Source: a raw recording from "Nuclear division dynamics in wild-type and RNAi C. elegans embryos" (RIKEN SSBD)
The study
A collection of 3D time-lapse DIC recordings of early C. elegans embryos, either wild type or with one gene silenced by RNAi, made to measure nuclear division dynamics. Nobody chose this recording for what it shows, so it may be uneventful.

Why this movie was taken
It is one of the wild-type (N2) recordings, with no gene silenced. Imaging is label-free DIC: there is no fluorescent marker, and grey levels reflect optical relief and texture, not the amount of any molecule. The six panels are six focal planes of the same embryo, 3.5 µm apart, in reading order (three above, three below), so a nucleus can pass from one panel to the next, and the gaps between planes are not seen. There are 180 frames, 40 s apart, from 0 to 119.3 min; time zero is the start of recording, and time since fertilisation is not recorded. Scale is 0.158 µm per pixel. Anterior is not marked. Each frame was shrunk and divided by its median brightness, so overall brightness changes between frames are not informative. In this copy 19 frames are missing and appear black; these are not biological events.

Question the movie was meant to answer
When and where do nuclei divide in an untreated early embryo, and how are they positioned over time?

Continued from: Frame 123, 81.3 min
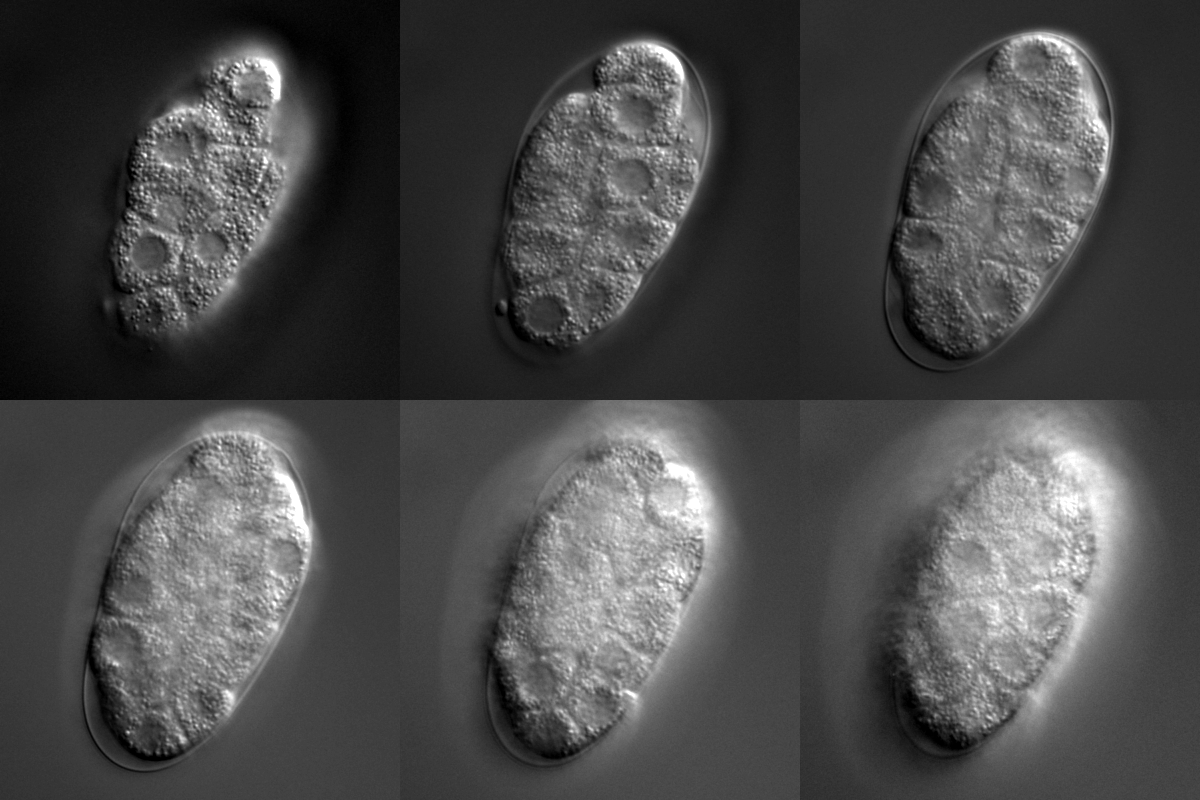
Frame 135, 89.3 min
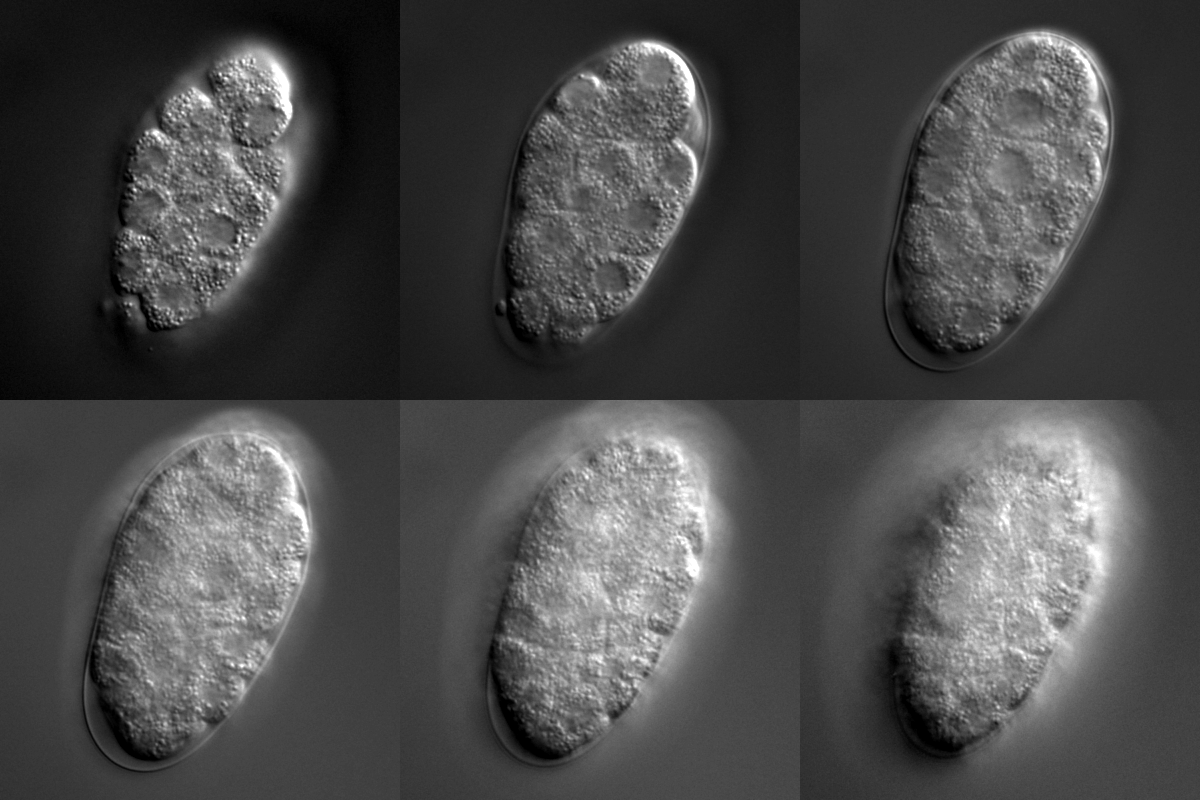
The presumptive Ea and Ep are continuing inward, and their neighbours now appear to be closing over them, which strengthens the gastrulation reading. Their two large nuclei, sharpest in the second plane at 81.3 min, lie mainly in the third by 89.3 min without losing their outlines. The posterior cell called P4 bulges forward over their former position, its nucleus moving about one nuclear width anteriorly, while other small, rounded cells appear along the nearby flank. From other work, Ea and Ep constrict apically through myosin as neighbours crawl over them. Myosin is unseen here, and some rolling could contribute.

The AB round toward 32 cells is meanwhile under way, with anterior members late. Deep cells lose nuclear outlines first, with new boundaries by 88.0 min. A superficial anterior nucleus disappears between 86.6 and 88.0 min. The anterior-tip cell's nucleus softens over a similar period, and a cleft separates two small lobes there by 89.3 min. E's longer cycle keeps these nuclei in interphase through the AB round.

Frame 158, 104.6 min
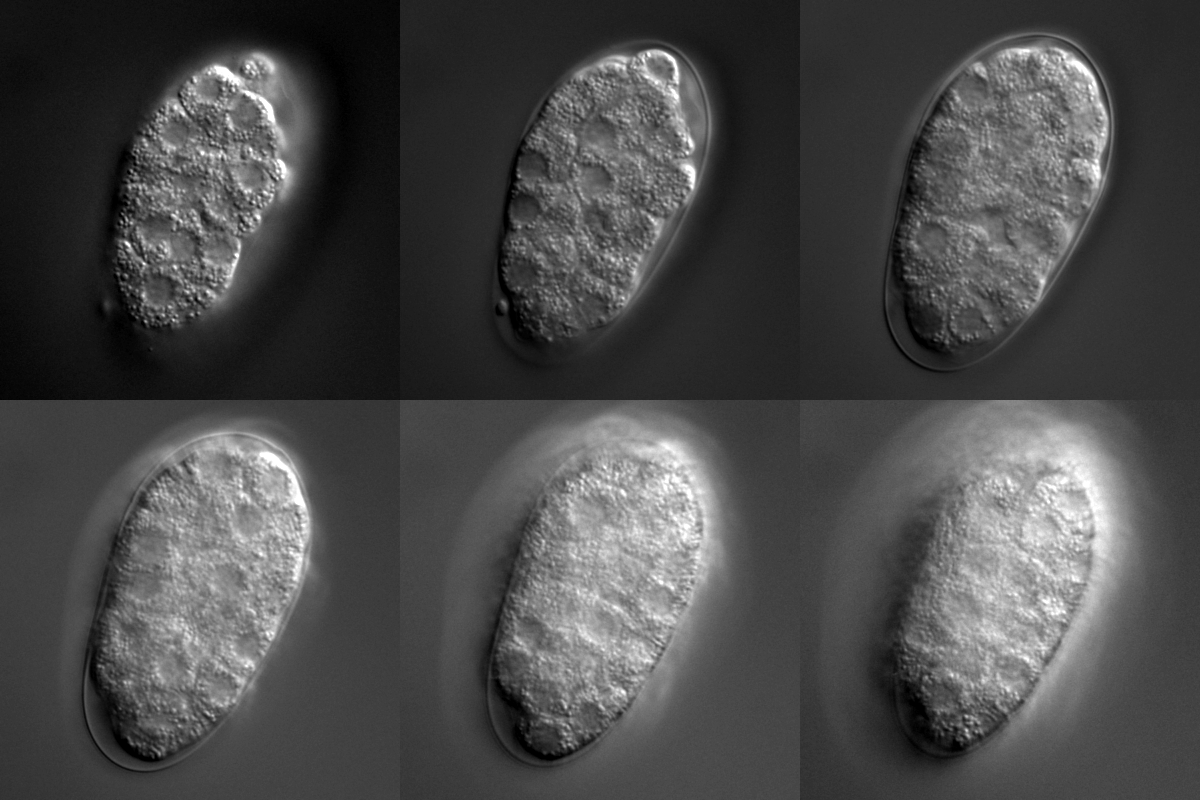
The AB lineage has probably completed its round to 32 cells, and most visible cells are back in interphase, with smaller, clear nuclei tiling the first two planes by 104.6 min. Superficial cells beside the gastrulation site also repack: rounded lobes and deep notches stand out at 97.3–99.3 min, then partly flatten. Local divisions followed by loss of cytokinetic tension would explain this, though neighbours crawling over the ingressing cells could contribute.

The presumptive Ea and Ep nuclei first reach the border of the third and fourth planes, then lose their outlines: Ea's by 91.3 min and Ep's by about 95.3 min, some 37–41 min after E divided. From other work, their cycle lasts about 42 min and they divide about 19 min after the MS daughters (PMC4152275), whose division here was at about 74 min. Both cells were therefore probably entering mitosis inside the embryo, Ea first. A nucleus visible from 101.3 min in the fourth plane near Ea's old place may be a daughter's, but neither spindle nor furrow is resolved, so the four-E stage is not established.

P4's nucleus stays crisp in the first plane over the former Ep site. The other P3 daughter, probably D, has meanwhile risen to the surface at the posterior. Its nucleus disappears between 100.0 and 101.3 min as two smaller ones appear on either side along the anterior–posterior axis, so it has probably divided. The rounded cell protruding at the posterior tip is its likely posterior daughter.

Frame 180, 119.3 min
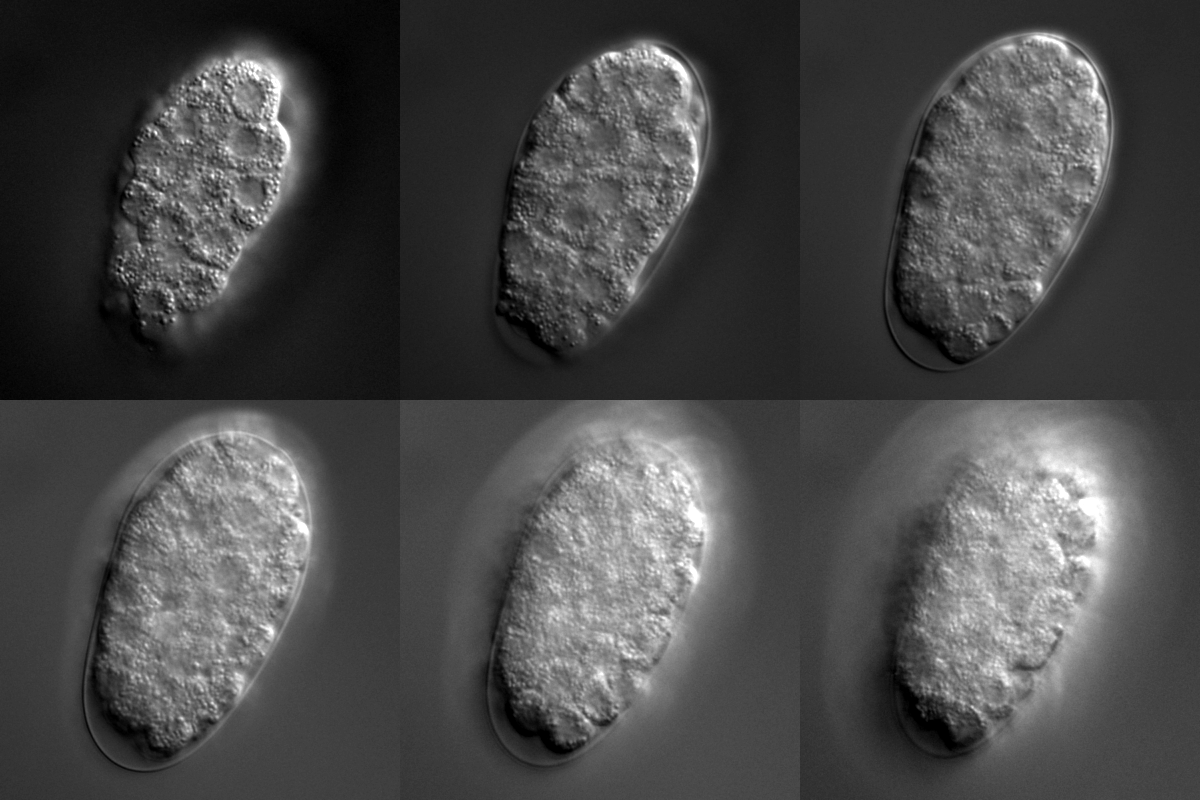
The AB lineage is probably entering its next near-synchronous division, from 32 toward 64 cells, about half an hour after the previous round. Superficial nuclei lining one flank in the second plane stay crisp through 112.0 min, soften by 114.6 min and are largely gone by 116.6 min, fitting envelope breakdown. By 119.3 min deep cells along the other flank form rounded lobes with sharp clefts, while small lobes and new boundaries appear anteriorly. Mitotic rounding and cytokinesis probably account for these shapes, though completion of the round is not established. Earlier AB rounds came about 16 min apart; in other work, cycles lengthen as cells become smaller.

Several nuclei near the posterior end and adjoining flank remain sharp, so the lineages are still out of step. P4's presumptive nucleus is one of them: it has kept its outline since soon after P3 divided, more than 50 min, as expected of the slow germline cycle. The protruding posterior-tip cell has settled against its neighbours by 109.3 min, probably through spreading adhesion and repacking. P4 and other neighbours cover the former Ea–Ep site, consistent with internalisation, but E's descendants cannot be identified.

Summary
This untreated embryo partitions its cytoplasm without growing, while polarity, cell contacts and the eggshell guide spindle placement. The two pronuclei lay together at 0 min. Their envelopes had gone by 2.7 min, and the zygote had cleaved into a larger AB and a smaller P1 by 6.7 min. AB divided from 18.7 min and P1 by 21.3 min, giving four cells. ABa and ABp divided across depth at about 31–32 min, EMS by 37.3 min and P2 by 40.7 min. AB rounds followed at about 46–48, 61–65 and 81–89 min, with another probably under way at 115–119 min. MS divided by 54.0 min and E by 54.7 min, P3 probably by 65.3 min, the MS daughters at about 74 min and D probably at about 100 min. The presumptive Ep nucleus moved inward at about 70 min and Ea's at about 78 min; both were deeper still by 89 min as P4 and other neighbours appeared to close over them, probably as gastrulation began. Their outlines then went at about 91 min (Ea) and 95 min (Ep), probably as they entered mitosis inside. From other work, PAR polarity sets the AB–P1 lag and contact signals orient EMS; neither is visible here.

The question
The movie answers this partly: fairly clearly through about fourteen cells, then progressively less so. Nuclear outlines disperse before furrows form, giving usable times at 1.3–4.7, 16.0–21.3, 28.7–32.0, 34.0–37.3, 39.3–40.7 and 52.7–54.7 min. The zygote, P1, EMS, MS and E divided along the anterior–posterior axis; AB's division skewed, and ABa and ABp divided across depth, as P3 probably did. Interphase nuclei became large and distinct, and some shifted between planes: E's rose to the first by 44.0 min. Chromosomes are unresolved, so anaphase is inferred. One missing frame hides MS's furrow, between 52.7 and 54.0 min. By 119.3 min, small overlapping cells prevent reliable counting or lineage identification, apart from a few followed nuclei such as P4's.

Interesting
1. AB rounds spread out, from roughly 13–16 min apart to about 23 and then 30 min. Rising nucleus-to-cytoplasm ratio or depletion of replication factors could slow them. Confidence is moderate, as late identities are uncertain. Track histone- and membrane-labelled lineages in embryos of altered size, and test checkpoint loss.

2. E rose while ABal and ABpl nuclei sank and ABpr spread posteriorly (37–44 min). The embryo may roll inside its shell, or divisions may displace cells locally. Confidence in rolling is low to moderate. Measure whole-embryo motion with labelled membranes and a shell reference, then perturb cortical actomyosin flow acutely.

3. The presumptive Ep nucleus sank about 8 min before Ea's, and both apparently before neighbours covered them. Nuclei might move inward ahead of ingression, or whole cells might already be moving; Ea might also be held back until the MS daughters beside it divide. Confidence is fairly high for the movement and its order, and low for the cause. Image an endoderm reporter with membranes and NMY-2, then compare nuclear and apical-surface positions with and without nuclear-anchoring proteins.

